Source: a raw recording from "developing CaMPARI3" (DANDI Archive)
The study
CaMPARI is a fluorescent calcium sensor that violet light converts permanently from green to red while calcium is high. Its fluorescence also dims reversibly on binding calcium, the opposite sign to GCaMP. To develop CaMPARI3, the authors expressed CaMPARI1 and candidate variants in mice with viral vectors and compared them by two-photon imaging of the living visual cortex.

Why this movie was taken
It is one of many recordings made to compare variants. Mouse phpV14-4 (P60) expresses CaMPARI1 variant 14 after retro-orbital injection of a PHP.N-capsid virus. Visual cortex, 120 µm deep by the recording's name, 950 nm excitation, recorded during visual stimulation (type and timing not stored). Left: fluorescence. Right: same area, with the fall below each pixel's 85th percentile in this clip shown as white, in units of estimated noise (1 black, 19 white). The clip is 150 frames, 0-59.6 s, about 0.4 s apart, each averaging 12 raw frames; it is a smoothed 172x172 px crop of a 512x512 field, enlarged twofold. Crop and excerpt were placed using the authors' traces, so not a random sample. No motion or bleaching correction; flickering mottle is noise, and movement, bleaching, stray light or vessel shadows can show. Scale not recorded.

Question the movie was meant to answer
Does the sensor's fluorescence change during visual stimulation, and if so where, when and how strongly?

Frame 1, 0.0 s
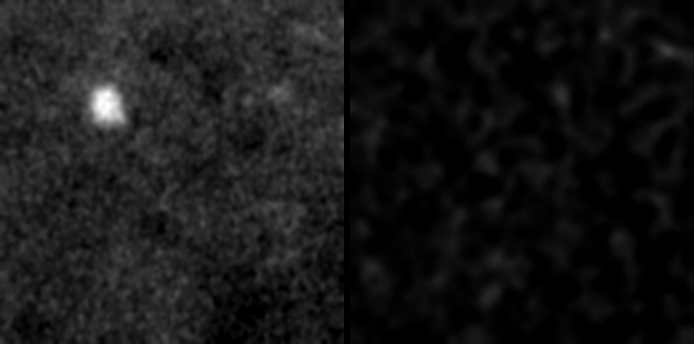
Neurons in the superficial visual cortex, probably near the layer 1-2 border at this depth, are carrying CaMPARI1 variant 14, delivered through the bloodstream by a capsid that crosses into the brain. When a visually driven neuron fires, calcium enters through voltage-gated channels. The sensor couples a photoconvertible fluorescent protein to calmodulin and a calmodulin-binding peptide, so calcium binding changes the chromophore's surroundings and dims it. Activity should therefore appear as a reversible fall in fluorescence that recovers as pumps and exchangers clear the calcium; CaMPARI1 in mouse visual cortex does dim in some neurons during drifting gratings (PMC9871923). The experiment asks whether visual stimulation produces such falls, and in which cells.

One compact, intensely fluorescent body, probably a neuronal soma, stands far above its surroundings. Either it expresses much more sensor or its sensor is mostly calcium-free; brightness alone cannot separate these, and an autofluorescent body is not excluded. The dim, grainy surround is probably neuropil, the mesh of dendrites and axons, with darker patches that could be vessels or weakly labelled cells. The dimming map is dark but not empty: the soma sits about three to four noise units below its own upper level, and the surround about two and a half. A small deficit shared by cell and neuropil fits a slight focus or brightness offset better than one active neuron, so there is no clear response yet.

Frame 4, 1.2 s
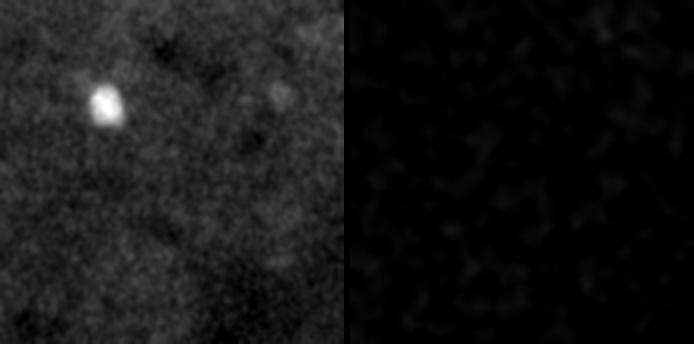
The tissue shows no response through this second: no cell dims. The bright soma instead brightens by about three to four per cent, and its small deficit in the dimming map shrinks from about three and a half noise units to just over one. There is no sign of a calcium rise large enough to quench variant 14. Spiking in neurons with little sensor, or single spikes too small to register, could still go unseen.

The surrounding neuropil brightens too, by one to two per cent, and the faint mottle fades everywhere at once. Calcium falling in every structure together could do this, but a slight return of focus or of shared brightness is simpler, and a change in mean brightness is more than a loss of graininess.

A second, much dimmer rounded body stands out across the field from the bright soma. It is probably a weakly expressing neuron or one partly out of focus, and it too shows no response. The small dark patches persist in place, as expected for vessels or unlabelled somata rather than activity.

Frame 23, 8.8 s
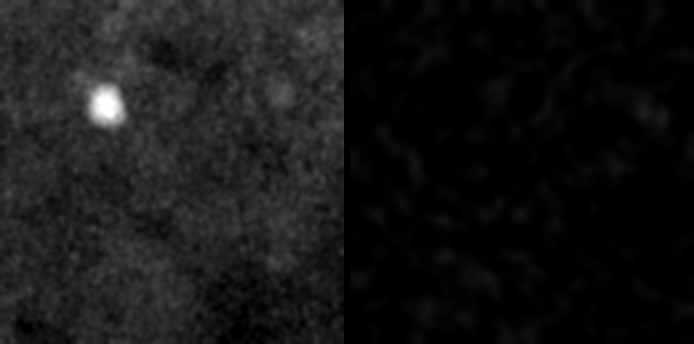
The cortex stays near its resting calcium level for these seven and a half seconds, with no convincing response in any cell. The bright soma gains a few more per cent by about 2 s, then stays within about four per cent of its fullest intensity and black in the dimming map, so it shows no sustained calcium rise large enough to quench variant 14. Either the stimulus has not yet driven this neuron, or its firing is too sparse for the sensor to register.

The weakly fluorescent body across the field looks slightly fainter at 8.8 s, and the map has a faint smudge beside it. This could be the start of a small calcium rise, but the smudge is barely above the mottle and not centred on the cell, so noise or a slight focus shift is as likely.

The mottle was weakest near 6.4 s and has since returned across the whole field as the neuropil lost two to three per cent of its brightness, so small shared brightness or focus fluctuations continue in the background.

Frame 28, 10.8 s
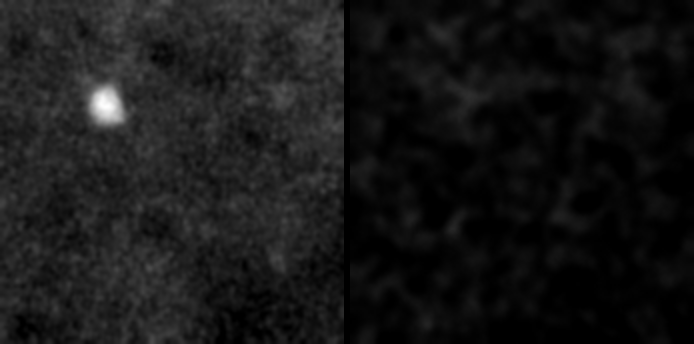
The whole tissue starts to dim between 10.0 and 10.8 s, after staying quiet since 8.8 s. The map lightens in a diffuse web across much of the field, and both labelled cell bodies join it at about five noise units: the bright soma loses about seven per cent of its fluorescence, the weak body across the field about ten, and the neuropil two to three. If variant 14 is reporting calcium, this could be the first sign of shared synaptic input and spiking raising calcium throughout the neuropil and in both somata.

The change is small, however, and it spans everything together, with brighter structures losing most. A small focus or brain shift would also dim the whole field, and increased blood volume can do so as well: activity-independent GFP in mouse visual cortex darkens at grating onset (PMC12119086). A response is therefore not yet established. Calcium-driven dimming in one neuron should deepen within the soma itself and outlast the surround.

The weak body was clearly visible again at 9.6-10.0 s before fading with the rest, so its faintness at 8.8 s was not the start of a lasting calcium rise.

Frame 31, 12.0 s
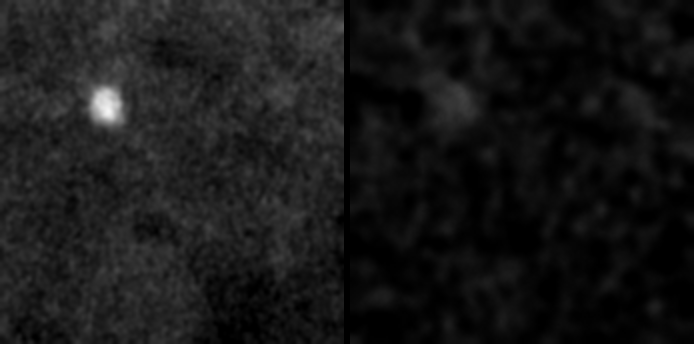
The bright soma now shows the best candidate yet for a calcium rise of its own. After holding nearly steady from 11.2 to 11.6 s, its dimming increases again and by 12.0 s forms a compact patch of about seven noise units centred on the cell body, while the wider web stays at about three. Its fluorescence is about twelve per cent below its resting level and patchier inside. If this is calcium, spiking has probably opened voltage-gated channels, and calmodulin binding is quenching variant 14 faster than pumps clear the ion.

Much of this loss, though, is the shared step that began at 10.4 s, and only the newest part sets the soma apart. The web has not faded, so a growing neuropil-wide calcium signal, a shared brightness change or axial movement all remain possible beneath the cell's own change. The dark patch near the soma has become smeared, which favours some movement. The weak body remains as dim as at 10.8 s and shows no further fall.

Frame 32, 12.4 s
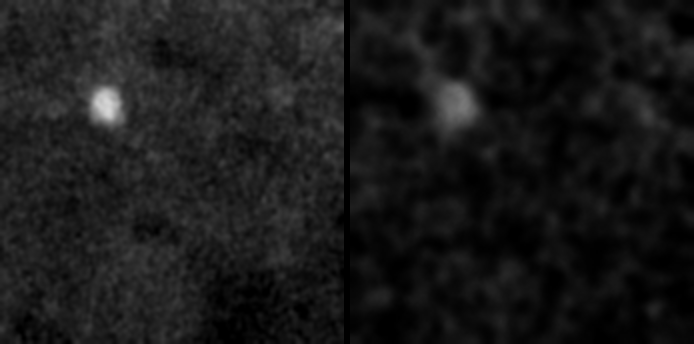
The bright neuron is probably now in a genuine calcium rise, because its dimming deepens far faster than that of its surroundings. In 0.4 s the fall over the soma grows from about seven to eleven noise units and fills a rounded patch that matches the cell body, whose fluorescence drops by about eight per cent. Calcium is probably entering with repeated spikes faster than pumps and exchangers remove it, so more of variant 14 becomes calcium-bound and quenched throughout the soma.

The surround is not quiet: the neuropil's dimming also rises, from about three to three and a half units, a loss of one per cent or so. Shared neuropil activity, blood-volume change or a small axial shift could therefore add to the somatic signal. The soma keeps its position and outline, and the dark patches nearby remain distinct, which weakens the sideways-movement explanation; recovery to baseline remains the test. A faint strand leaving the soma could be a proximal dendrite sharing the rise, but it only just exceeds the mottle. The weak body stays at its earlier dimmer level. Without stimulus timing, the activity cannot yet be called visually evoked.

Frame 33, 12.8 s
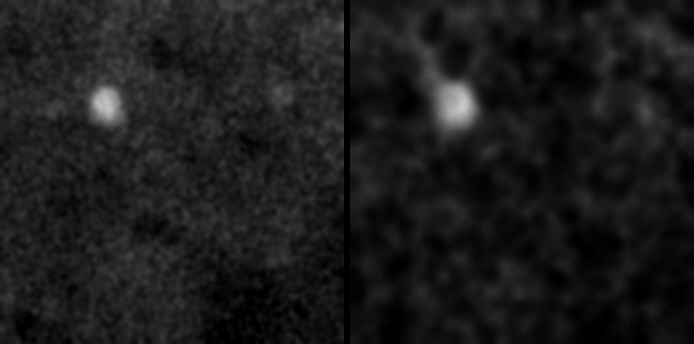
The bright neuron's calcium is probably still climbing, with entry through voltage-gated channels outpacing removal. Within 0.4 s, dimming over the soma deepens from about eleven to fifteen noise units, and its fluorescence falls by another nine per cent. The steps are not yet shrinking, so variant 14 has not reached a plateau, as continued firing or slow calcium binding by the sensor would predict.

The strand that barely exceeded the mottle is now a continuous process tapering from the soma, at about eight to ten units dimming much less than the cell body. It is probably a proximal dendrite filling with calcium as spikes propagate back into it. A fainter line on the other side of a dark gap is less certain. Branch-shaped dimming favours activity in one neuron, although any labelled process also stands out when the whole field loses brightness, and the neuropil is still dimming, now by about four units.

The weak body across the field becomes clearer as the soma dims, which a small axial shift could produce if the cells lie at different depths. Recovery remains the test.

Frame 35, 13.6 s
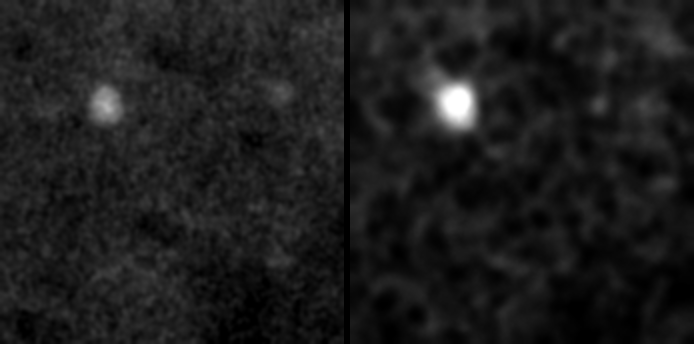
The bright neuron's calcium is probably nearing its peak, because variant 14 quenches further but in shrinking steps. Dimming over the soma grows from about fifteen noise units to the top of the map's range, reached in its centre at 13.2 s and across most of it by 13.6 s. The map can no longer show a plateau, but fluorescence can: it falls by about six per cent, then three, ending roughly a third below rest. Firing may be slowing, or the sensor may be catching up with calcium that has already entered.

The whole field reaches its dimmest level too, with neuropil some five to seven per cent below its earlier brightness and brighter regions losing most. Neuropil calcium, increased blood volume or an axial shift could cause this, and part of the soma's fall must be shared with it. The soma's fractional loss is still far larger than that of the neuropil.

The presumed dendrite is strongest at 13.2 s, and by 13.6 s only its farther part has weakened, by about one unit, too little to call recovery. The weak body changes little as the soma keeps falling.

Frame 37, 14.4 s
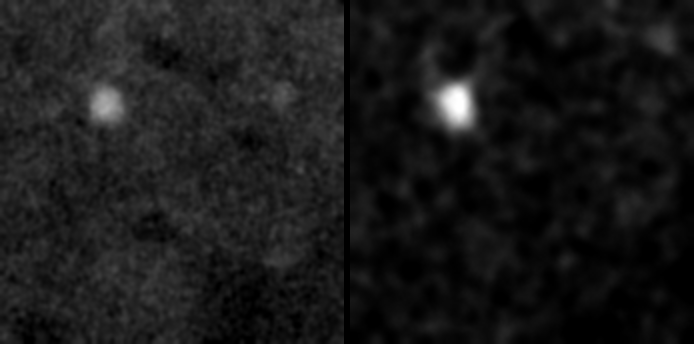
The bright neuron has probably passed its calcium peak, with pumps and exchangers beginning to outpace entry as firing slows or stops. Its fluorescence is lowest at 13.6-14.0 s. By 14.4 s the saturated core of the dimming map has shrunk to a narrower strip, the flanks have faded, and the soma is two to three per cent brighter and more even. Most of the dimming remains, so variant 14 is still largely quenched. This slow start to recovery could reflect lingering somatic calcium or slow release from the sensor.

The presumed dendrite fades from about eleven to eight noise units near the soma. Faster clearance in a thin process could explain this, but the neuropil's dimming falls by a similar proportion, from about four and a half to just over three units, so the process may simply be following the field.

That shared change in brightness, focus or neuropil calcium also accounts for part of the soma's apparent recovery. Return towards baseline over the next seconds would settle it. The weak body shows no response of its own.

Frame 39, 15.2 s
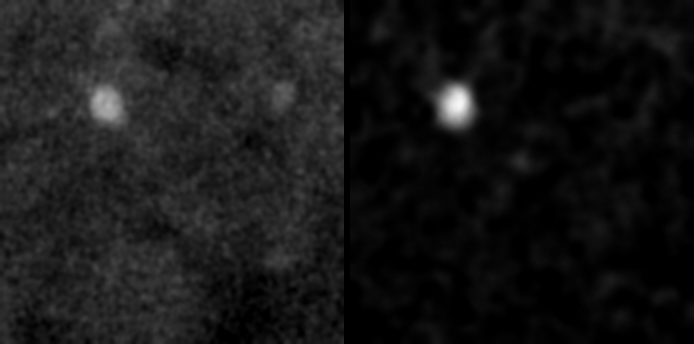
The bright neuron continues to recover slowly, probably because pumps and exchangers are clearing calcium from its soma while variant 14 lets go of it gradually. Part of the dimming core stays at the top of the map's range at 14.8 s, then drops just below it by 15.2 s, when the soma averages about sixteen noise units and its fluorescence has edged up by three to four per cent. Most of the sensor's response remains, so recovery is far slower than the steep onset between 12.0 and 12.8 s. Lingering somatic calcium, continued sparse spiking or slow sensor unbinding could each explain this; purified parent CaMPARI1 releases calcium at about 0.3 per second (PMC6202339).

The surround recovers sooner: neuropil dimming drops to little more than two units while the soma stays strongly quenched, which points to a signal of the cell's own. The remaining dimming is now a rounded patch matching the cell body, while the presumed dendrite has weakened to about five units, close to the mottle. Faster clearance in thin processes would fit, but so would its following the field. The weak body, slightly clearer at 15.2 s, still shows no response.

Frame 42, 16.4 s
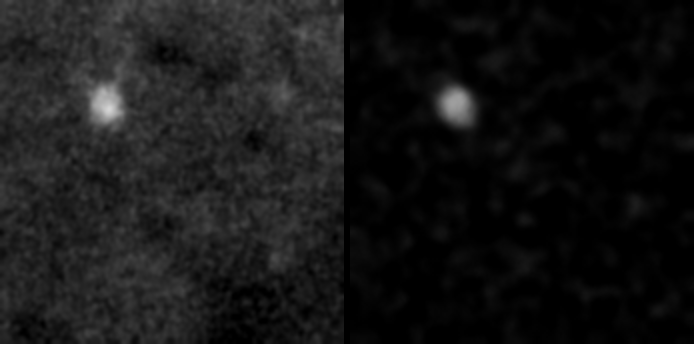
The bright neuron is now clearly recovering, as pumps and exchangers probably lower its somatic calcium and variant 14 returns to its bright, calcium-free state. Dimming over the soma falls from about sixteen noise units at 15.2 s to twelve at 16.4 s, in steps that shrink, while its fluorescence rises by nine to ten per cent. About a quarter of the remaining signal is lost in 1.2 s, still slower than the onset. Calcium clearance, slow sensor unbinding or occasional further spikes could set that pace.

The surrounding neuropil brightens by less than one per cent, so a shared brightness change cannot explain this recovery. Reversal largely confined to the cell body argues for calcium rather than bleaching. However, the weak body fades by 16.4 s as the soma brightens, the reverse of their opposing change at 12.8 s, so a small axial shift may still contribute. Its dimming barely registers in the map, so it is not a response.

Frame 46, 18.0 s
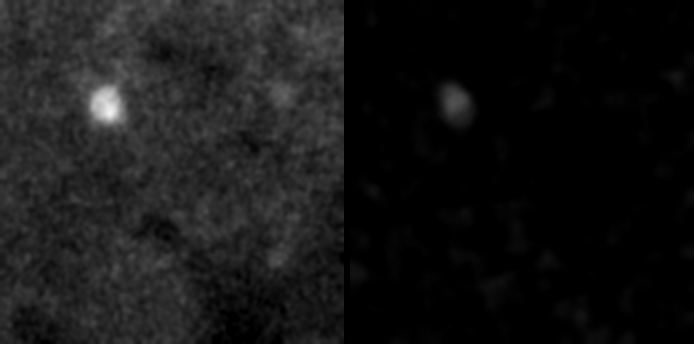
The bright neuron recovers much of its remaining signal here, as pumps and exchangers probably bring somatic calcium down towards rest and variant 14 returns to its bright form. Dimming over the soma eases only from about twelve to eleven noise units by 17.2 s, then falls to roughly seven by 18.0 s, while the cell brightens and regains a compact, round outline. Half of the peak loss has been recovered by about 17.6 s. Simple clearance after firing stops should slow with time rather than quicken. A few late spikes may have held calcium up until about 17.2 s, but the neuropil also brightens by two to three per cent over the interval, so a small shared brightness or focus change probably adds to it.

The remaining dimming is stronger on one side of the soma, which could be uneven calcium or a slight shift of the cell. The weak body now brightens along with the soma, so the opposing changes I noted at 12.8 and 16.4 s are not a consistent pattern.

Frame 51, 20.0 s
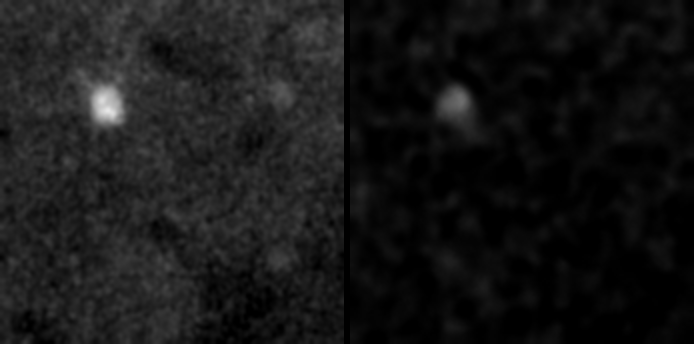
The bright neuron's recovery stalls and partly reverses, but whether calcium is rising again is uncertain. Dimming over its soma eases from about seven to five noise units by 18.8 s, then climbs to nine by 20.0 s as the cell loses about seven per cent of its fluorescence. A few renewed spikes could let in calcium before the first load is fully cleared, quenching variant 14 again.

Movement or a shared brightness change is at least as plausible. From 19.2 s, faint dimming spreads across the whole field, neuropil falls by about three per cent, and the dark patch below the soma loses contrast. Short spurs stand out on the soma's fluorescence, suggesting that a slightly different plane may be in view. The dimming gains a faint tail on the opposite side, which could be a proximal process sharing calcium or simply a displaced cell edge. The incomplete recovery therefore still supports a first calcium transient, but not yet a second one. Stronger dimming confined to the soma would favour renewed firing.

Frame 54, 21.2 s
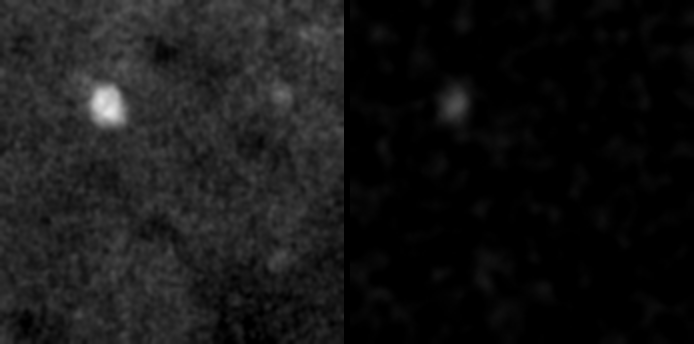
The bright neuron regains only part of its dip, so some of the rise at 20.0 s may have been renewed calcium rather than movement. Dimming over its soma falls from about nine to seven noise units by 21.2 s as the cell brightens by about three per cent, and then levels off.

The tail beside the soma is gone by 20.8 s, and the mottle fades across the whole field. Neuropil and cell outline changing back together suggest the tissue settling into its earlier plane, so the tail was probably a displaced edge rather than a calcium-filled process.

Yet the neuropil ends within about one per cent of its 18.8 s brightness, while the soma stays about four per cent below its own. A few spikes at about 19-20 s, with calcium and variant 14 slow to recover, would leave such a remainder; lingering calcium from the large event alone would not account for fluorescence below the level already reached. A small residual axial shift could still contribute. The weak bodies show no response.

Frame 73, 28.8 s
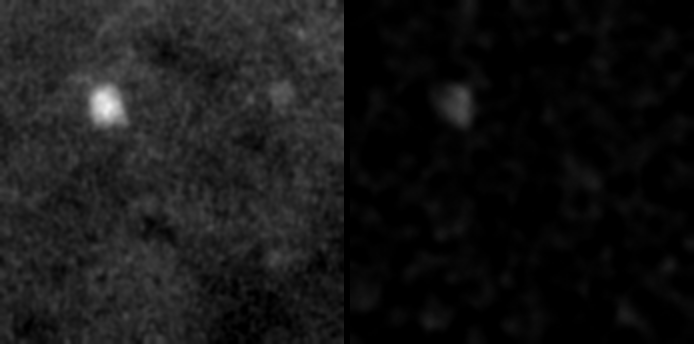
The bright neuron comes close to rest, which strongly supports a reversible calcium transient. Dimming over its soma eases from about seven noise units at 21.2 s to five by 24.8 s and two by 26.8 s, when its fluorescence is within a few per cent of its starting level. From the 14 s peak, recovery took roughly twelve seconds against about two for the steep onset. Purified CaMPARI1 releases calcium with a half-time near 2.4 s (0.29 per second, PMC6202339), so unbinding could shape the early recovery, but so long a tail more likely needs slow somatic clearance or sparse late spikes; bleaching would not reverse.

By 28.8 s the soma has dimmed again, to about eight units, losing a tenth of its 26.8 s fluorescence. A few new spikes could be admitting calcium, but the patch is wedge-shaped and follows one side of the cell, the neuropil loses two to three per cent, and the weak body, clearest at 26.4 s, fades too. A shared focus or brightness change probably exaggerates both the recovery's end and this new dip. Deepening within the soma alone would favour renewed firing.

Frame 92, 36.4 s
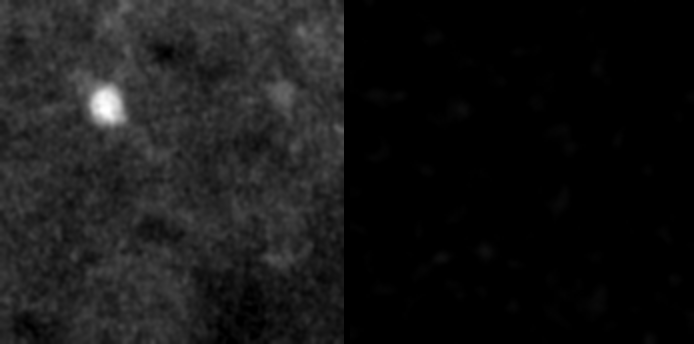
The bright neuron drifts back towards rest, with somatic calcium probably approaching baseline, but not in one step. The dip at 28.8 s shrinks from about eight noise units to five or six by 30.0 s and two by 31.6 s. The soma then dims again, to four or five units from 32.8 to 34.8 s, before easing to little more than two by 36.4 s, where its fluorescence is about five per cent short of its starting level.

A few spikes with quick clearance could explain the first dip, but so could a brief shift of the cell. The second is shallower, four to five per cent, and the mottle rises across the field with it while the neuropil loses one to two per cent, so a shared brightness or focus change is a ready explanation. Further calcium events remain possible but unproven.

Fluorescence this close to its upper level argues against appreciable bleaching or permanent photoconversion, and supports reversible quenching during the large 12-14 s transient. The weak body and neuropil show no response of their own.

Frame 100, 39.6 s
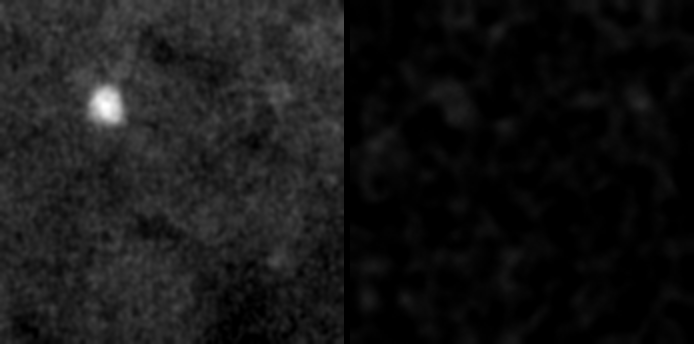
The bright neuron returns fully to rest and then dims slightly, more likely through tissue movement or a shared change than new firing. Its soma regains the fluorescence it had before the large transient by 37.2-37.6 s, so nearly all of its variant 14 is calcium-free again and little was lost to bleaching. It then fades by about three per cent by 38.4 s and nine by 39.6 s, when the map reaches four to five noise units, in an arc along one side rather than filling the cell as in the 12-14 s transient.

The rest of the tissue shifts first. A thin process curving from the soma, probably a dendrite, is visible until about 37.2 s and lost by 37.6 s. The weak body fades by 38.4 s as faint dimming spreads across the field. Staggered changes in structures probably at different depths suit a slow axial drift. The weak body carries its own smudge of four to five units from 38.4 s, but with this background it is not a convincing response. A few spikes in the bright neuron remain possible; deepening confined to its soma would support them.

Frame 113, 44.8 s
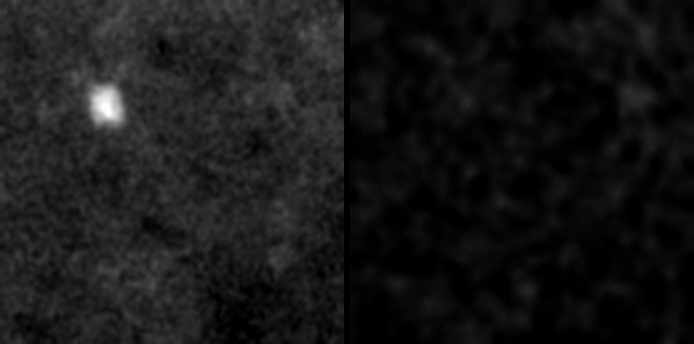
The bright neuron dips twice in this interval, and only the first dip could well be a small calcium rise. By 40.4 s, dimming fills the soma as a rounded patch of six to seven noise units rather than the arc of 39.6 s, so renewed spiking deserves more weight than I gave it. The dip weakens by 41.2 s and is gone by 42.4 s. A few spikes would admit far less calcium than the 12-14 s burst, allowing a quicker return of variant 14 to its bright form.

Movement remains a serious alternative, since neuropil and the weak body are dim at 40.4 s too. At 42.4 s, as the soma brightens, two thin processes, probably dendrites, appear beside it, the weak body sharpens and the mottle almost vanishes, all consistent with a return to a favourable focal plane.

Between 44.0 and 44.8 s everything dims together: the soma by about five per cent, to four noise units, neuropil by three and the weak body by more, as the processes fade. Such a shared step is unlikely to be one neuron firing. The weak body's smudge, about six units, is therefore not a convincing response.

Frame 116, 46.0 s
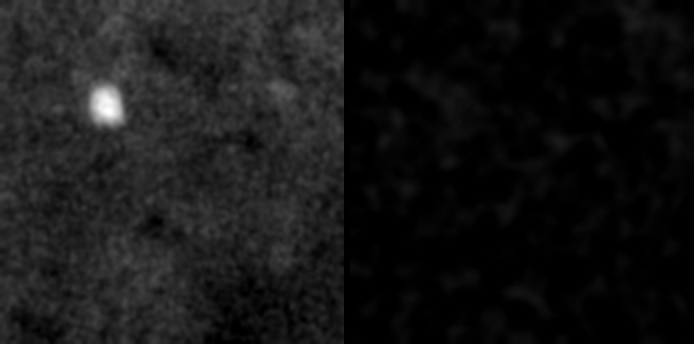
The bright neuron stays slightly below rest, with no sign of a new calcium rise. Its soma recovers only about two per cent and remains some five per cent below full intensity, at three to four noise units, while the background falls from between two and three units to below two. By 46.0 s the soma is a little dimmer than the field change alone would leave it. That could be a small calcium load, but the difference is too slight to separate from focus.

The weakly fluorescent body recovers the loss I noted at 44.8 s. Its smudge, about six units, shrinks to five at 45.2 s and three by 45.6-46.0 s as the body becomes distinct again. A small calcium load being cleared would look like this. However, the web across the neuropil fades over the same second, so tissue returning towards a favourable focal plane or shared brightness explains both more simply. This cell still gives no convincing response, and nothing here resembles the bright neuron's 12-14 s transient.

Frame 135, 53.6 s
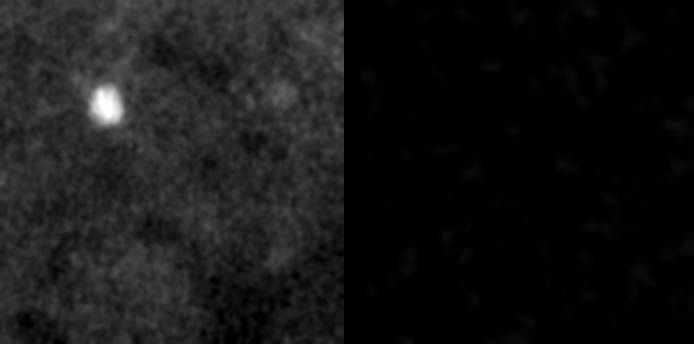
The bright neuron stays near rest for these seven and a half seconds, with its somatic calcium probably close to baseline and most of its variant 14 in the bright form. It is not perfectly steady: the soma sits about four noise units down at 46.4 s, three to four at 49.2 s and two to three at 51.6-52.4 s, each a loss of only a few per cent that recovers within a second or two, and it is back near full intensity by 53.2 s. Sparse spikes could cause such ripples, but small focus changes would too, and none stands clear of the background. Near-full brightness this late again argues against lasting bleaching or photoconversion.

The tissue mostly stays near a favourable focal plane. From 47.2 s two faint processes, probably dendrites, leave the same side of the soma, and the weak body is distinct apart from a brief fade near 51.2 s. A second weak body further from the soma is visible, varying in contrast. The neuropil web has nearly vanished, without any sign of a response. Because the map shows only falls, brightening above its reference would be hidden, but the soma shows no clear rise in fluorescence.

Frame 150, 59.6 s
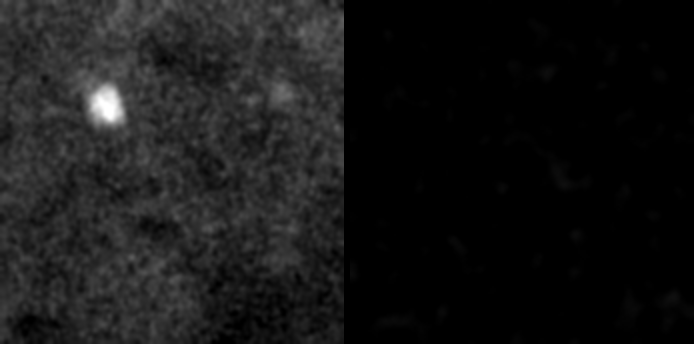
The bright neuron probably has one more small, brief calcium rise before ending the clip at rest. Dimming begins faintly over its soma at 54.4 s, fills the cell body at about seven noise units by 55.2-55.6 s, and is almost gone by 56.8 s. At its deepest the cell has lost about eleven per cent of its fluorescence. A few spikes could admit this much calcium, far less than the 12-14 s burst.

This dip is the one most confined to the soma. Neuropil falls by less than one per cent, the faint processes beside the cell persist, and the weak body, which fades a little at 54.4 s, is recovering while the soma is dimmest, so a shared brightness change is unlikely. A small axial shift is not excluded. Most of the loss recovers in about 1.6 s, faster than purified CaMPARI1 releases calcium (half-time near 2.4 s, PMC6202339). If the dip is calcium, slow sensor release alone would not explain the large transient's long tail; prolonged calcium or late spikes become likelier.

By 59.6 s the soma is back within a few per cent of full brightness. The clip therefore supports one strong, reversible response in one neuron, with smaller dips unproven and any link to the visual stimulus untested.

